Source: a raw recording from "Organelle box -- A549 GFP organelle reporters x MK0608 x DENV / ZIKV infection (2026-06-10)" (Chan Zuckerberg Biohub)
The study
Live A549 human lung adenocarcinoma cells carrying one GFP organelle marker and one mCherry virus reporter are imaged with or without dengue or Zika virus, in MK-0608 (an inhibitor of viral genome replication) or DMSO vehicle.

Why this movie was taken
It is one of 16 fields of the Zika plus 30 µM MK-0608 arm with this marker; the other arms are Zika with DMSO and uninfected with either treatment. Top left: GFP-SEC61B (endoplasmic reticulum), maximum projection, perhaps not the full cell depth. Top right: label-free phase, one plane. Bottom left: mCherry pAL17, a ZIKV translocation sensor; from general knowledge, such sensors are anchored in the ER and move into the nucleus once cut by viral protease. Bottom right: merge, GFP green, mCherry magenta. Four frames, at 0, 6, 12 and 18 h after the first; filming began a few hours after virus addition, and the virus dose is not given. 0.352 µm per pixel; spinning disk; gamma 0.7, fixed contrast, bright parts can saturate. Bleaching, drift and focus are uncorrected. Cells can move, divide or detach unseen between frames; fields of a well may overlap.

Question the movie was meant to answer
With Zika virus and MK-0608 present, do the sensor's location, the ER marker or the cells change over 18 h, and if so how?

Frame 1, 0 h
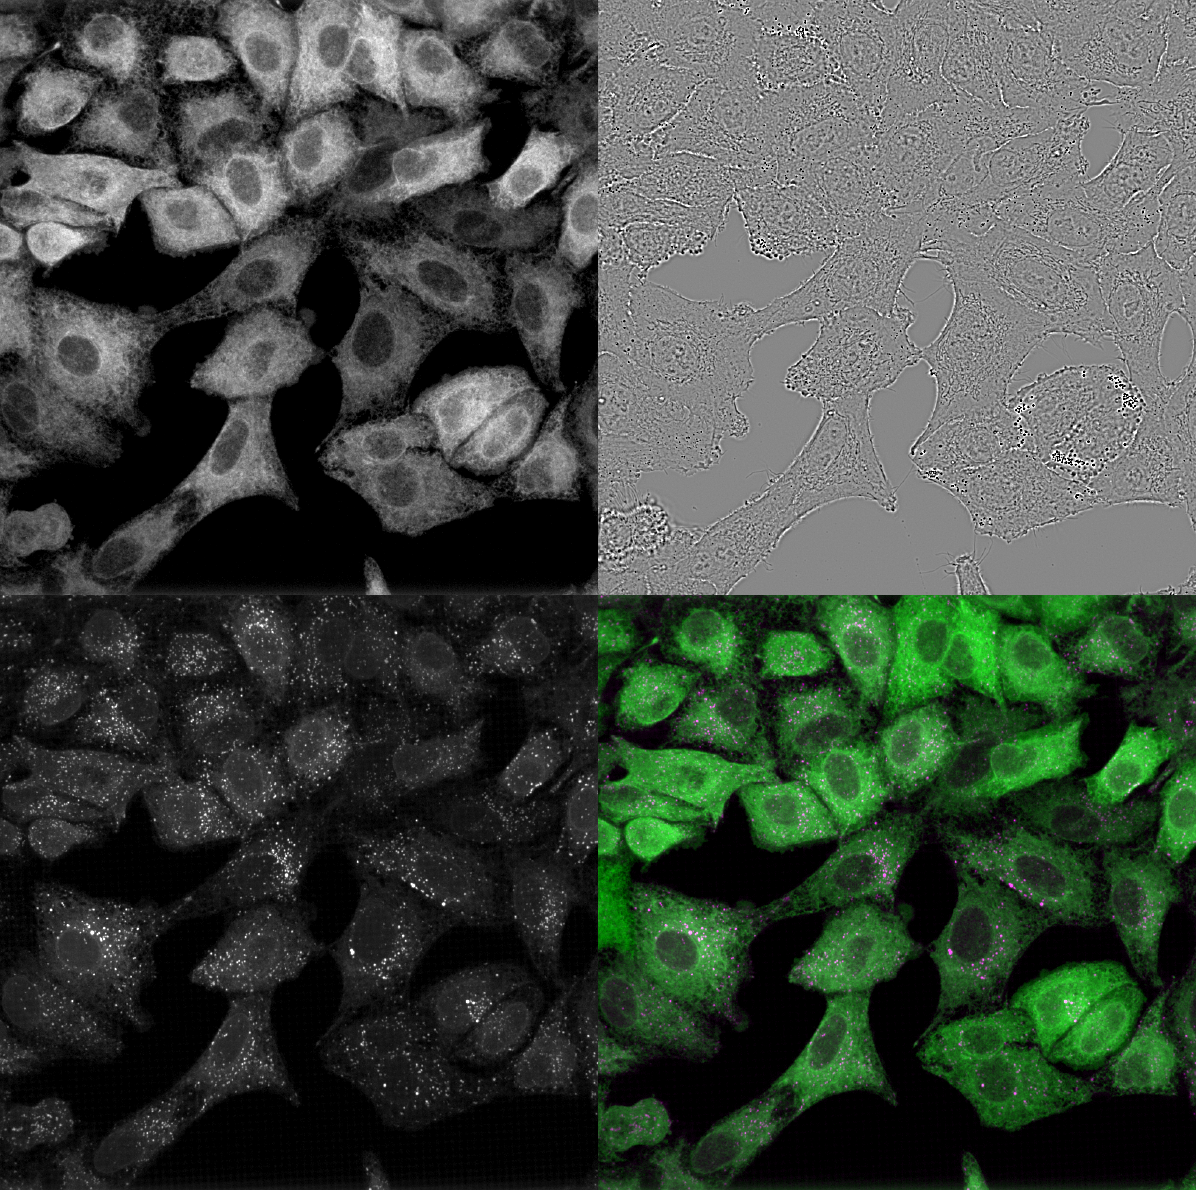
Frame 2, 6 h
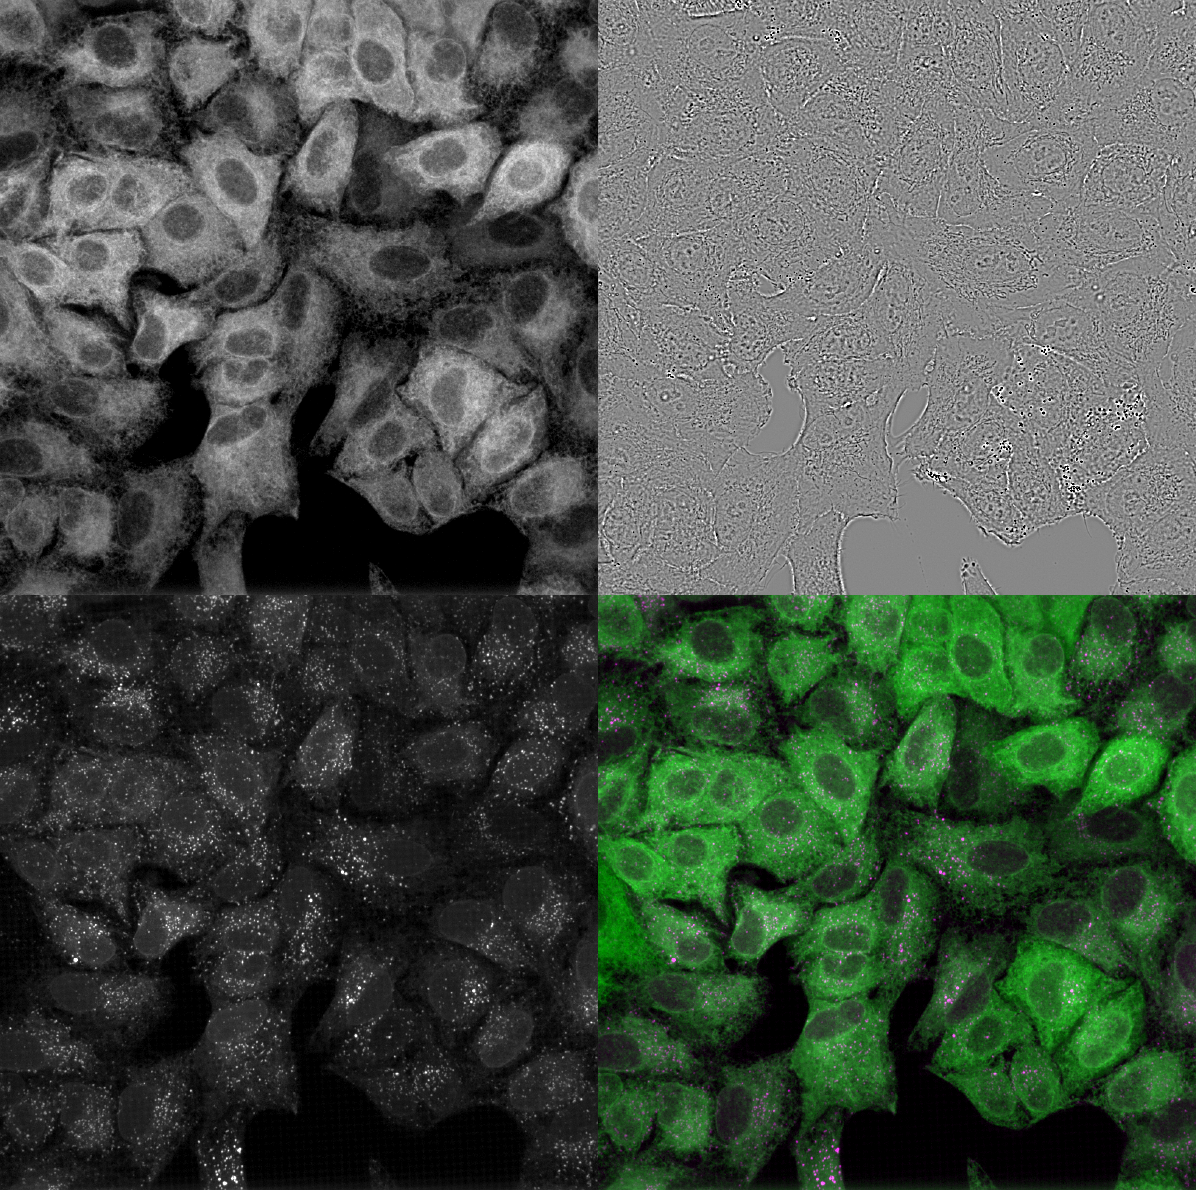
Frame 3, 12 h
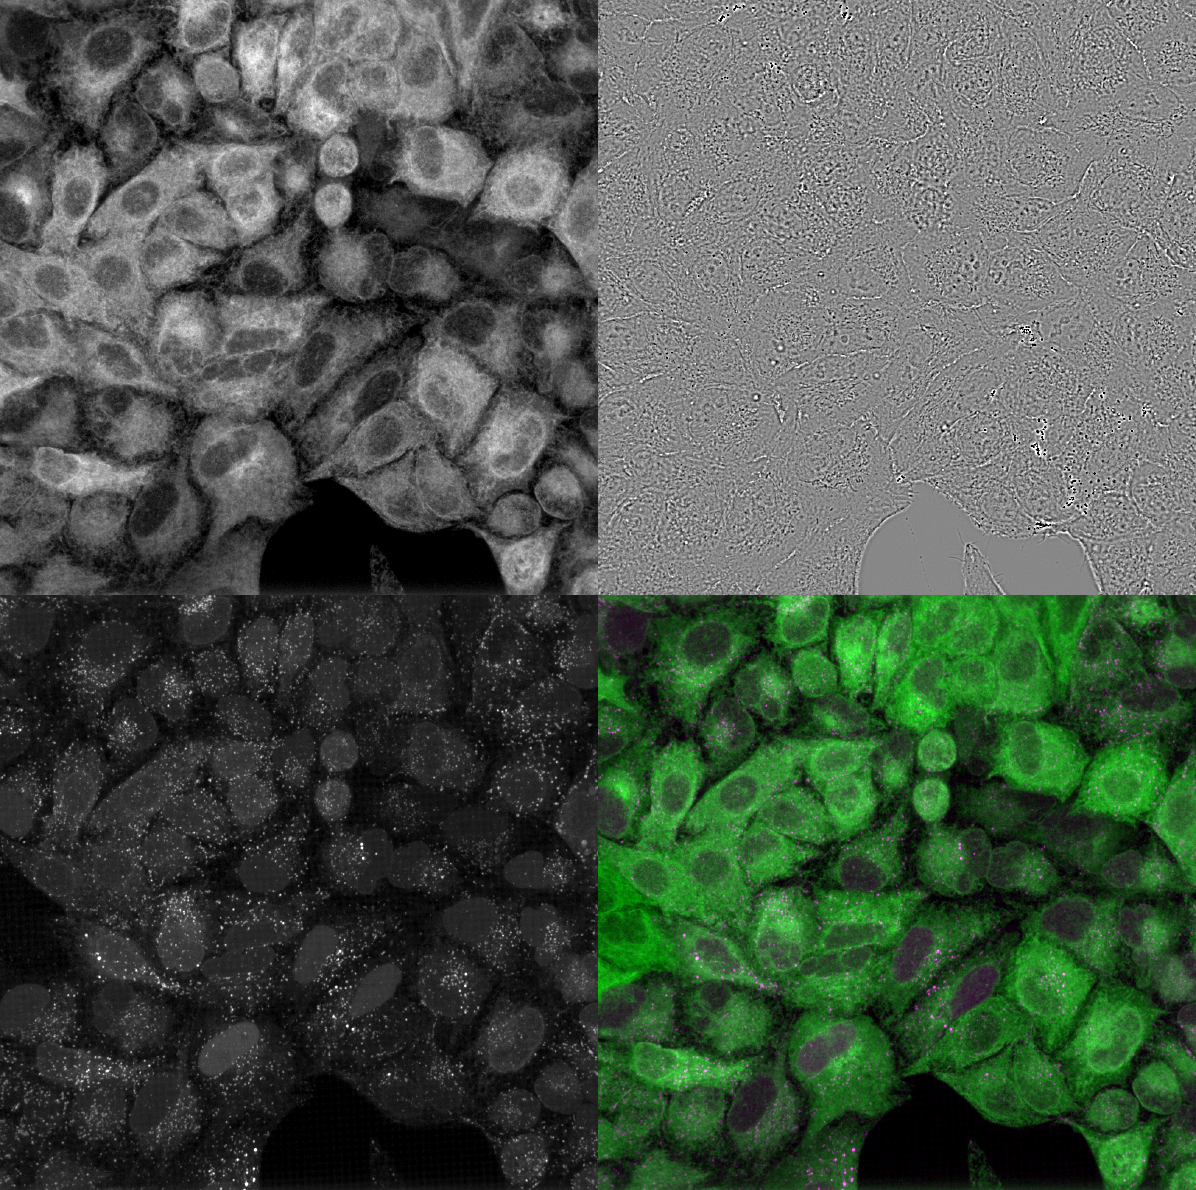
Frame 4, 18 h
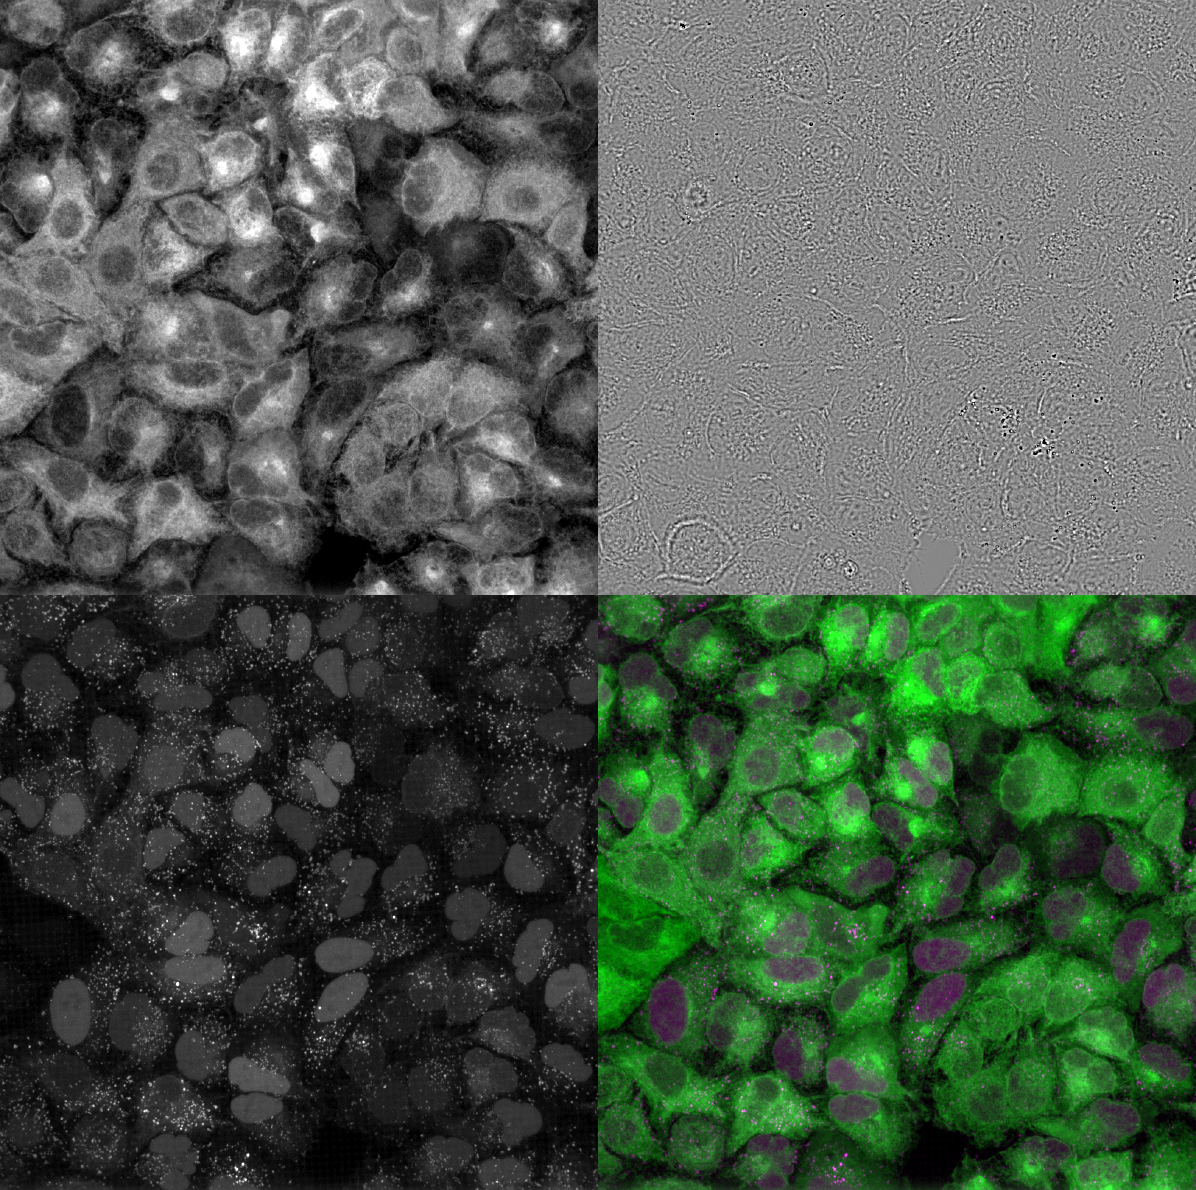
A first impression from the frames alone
An island of apparently non-responding cells occupies the site of the early compact, granular-edged pair. Seen: at 18 h several crowded cells here keep reticular SEC61B and dim nuclei, while cells around them have filled nuclei and juxtanuclear ER masses. At 0 h the same site held a compact pair with bright ER and a collar of granular phase material, which thins by 12 h and is no longer distinct at 18 h. Inference: resistance may be inherited or local. The founders may have escaped the inoculum (compact shape, covered surface, late attachment), may have mounted an early interferon response, or may activate MK-0608 better. At least one bright cell at the island's edge does form a mass, so protection is not uniform, and six-hour gaps make lineage uncertain.

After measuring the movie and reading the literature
Six neighbouring cells look uninfected amid responders
In a Zika-treated dish with an antiviral drug, six neighbouring cells, probably the offspring of three granule-bearing founders, still look like uninfected cells after 18 hours while most cells around them have changed; whether they truly escaped infection was not tested, and the patch could be chance enlarged by cell division.

Not tested: whether these cells hold virus (no antigen or RNA stain) and whether they are truly related (six-hour gaps). The one cluster test that respects pairing came out against anything special.

Seen: by 18 h most cells of this Zika plus MK-0608 field have sensor-filled nuclei and concentrated SEC61B. Of 66 cells outside the island 40-43 show both signs, against 0-2 of 48 in one uninfected, drug-treated field. Published work describes one-sided gathering of modified ER in Zika-infected A549 cells. Six adjacent cells, 6 of 6 marked, show neither sign; so do 8-11 of the other 66. Island nuclei (median 5.3) match uninfected nuclei (5.0, p=0.57) and differ from neighbours (10.5, p=0.001). Average GFP and cytoplasmic sensor match the neighbours', so contrast or bleaching did not create the island. The maximum projection might still flatten ER in a crowded group, and the ER sign is imperfect: many uninfected cells score positive on it, and the island is even flatter than they are.

The origin story changes. Four granule-bearing cells occupied the site at 0 h, the compact pair A and B plus C and D. Quiet cells map to A, C and D; B's presumed progeny probably respond, though B began brighter and its daughters' ER lies within the uninfected range. C and D had little sensor from the start, so their dim nuclei say little; A had ordinary sensor. Granules thin and scatter but stay enriched at 18 h.

Is sparing a family trait? Neighbouring nuclei share sensor level field-wide (0.75, 26 pairs), which shared infection history or shared reporter level would give. Keeping such pairs together, a double-negative patch this size arises often by chance (p=0.16-0.24). Simple shuffles at the chosen site give tiny p values, but the site was chosen for its outcome.

Do granules predict sparing? No usable repeat in three other drug-treated infected fields, and no link in the vehicle field. Granule-rich cells also occur without infection, and beaded margins elsewhere in this field precede both outcomes.

Best reading: a few neighbouring lineages escaped or lagged, division enlarged the patch, and low reporter exaggerated it. Heritable resistance is about 7%; interferon and drug activation have no readout here. The nearest opened paper already reports strong heterogeneity and early virus-free cells in dengue and Zika cultures. What remains new is one spatial patch in one field. Ten-minute filming with NS3 or dsRNA staining would decide.

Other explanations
1. Low reporter exaggerates it (about 35% as an important part of the nuclear readout). For: C and D were dim from 0 h (3.0 against median 5.6, quartiles 4.7-8.5) and stay at 3-4 until 12 h (D2 5.4-5.6); sensor-dark patches occur in infected D4_14 and D4_7 and in uninfected+MK. Against as sole cause: A had ordinary sensor (6.3 at 0 h; presumed progeny 6.8-7.1), and all six lack ER masses, though that sign is not specific.
2. Resistance carried by a granule-rich state (about 8%). For: quiet A, C and D all bear granules (9.5 v 2.0 spots per 1000 px at the site). Against: B bears them and probably responds; no nuclear link in D4_6 or C4_12, and ER mass in granule zones is not lower in D4_14, D4_6, D4_7 or C4_12 (p_low 0.76-1.0); beaded margins also occur at 0 h around the left gap, where both quiet and responding cells later lie. Granule-rich cells exist without infection; their identity was not tested.
3. Crowded or epithelioid cells have flat ER whatever their infection (not excluded; about 20% as part of the ER readout). For: the island is flatter than uninfected cells (p=0.014).
4. Local interferon or better MK-0608 activation (under 10% each): untested; responding cells abut the island, which disfavours but does not exclude a diffusible shield.
5. Projection, focus, bleaching or display artefact (under 5% for the whole finding): same-frame neighbours are the control, but a projection that misses depth in a taller, crowded group could flatten ER.

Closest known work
Nearest: PMC5826272 (passages opened; viscRNA-Seq). Same: large cell-to-cell differences in dengue and Zika load in one dish, with virus-free bystander cells early. Differs: Huh7, sequencing, no position or lineage, no drug; for dengue it recovered no uninfected cells late. PMC9640912 (passages opened; FlavER). Same: ER-anchored reporter goes nuclear after flavivirus protease cleavage, from about 8 h, correlated with ER signal. Differs: live dengue imaging in U2OS; no spared islands in passages read. PMC13288479 (passages opened). Same: Zika in A549 gathers replication vesicles and modified ER on one side of the nucleus. Differs: no spared clusters in passages read. PMC13307960 (opened, a check, only references matched; abstract): heritable innate-gene states in macrophage clones, not flavivirus. Left as new: only a spatial patch of six quiet cells in one field, possibly by lineage.

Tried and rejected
Automatic segmentation missed dim nuclei, so nuclei were marked by hand. The island is not the field's lowest cluster for nuclear signal (436,192 is lowest) or for 5- and 6-cell ER mass (118,250); it is lowest only for 7-cell mass, p=0.057. Granule zones predicting few filled nuclei: D4_10 p=0.023 and D4_7 p=0.036, but D4_7 is sensor-dark; D4_14 0.10, D4_6 0.85, C4_12 0.20, uninfected 0.73. Low ER mass in granule zones: D4_10 p=0.081, the others 0.76-1.0. The granule detector also takes debris. Field-level ER peaks rise in the main movie (43 to 79), D4_14 (45 to 72), D4_7 (30 to 58) and C4_12 (65 to 96), fall in uninfected+MK (28 to 15), but are flat in D4_6 (77 to 68). Nucleus and ER mass are only weakly correlated per cell (Spearman 0.25). A dim pair (390,185; 408,221) with high mass index was not used as evidence, since bright neighbours may inflate it.

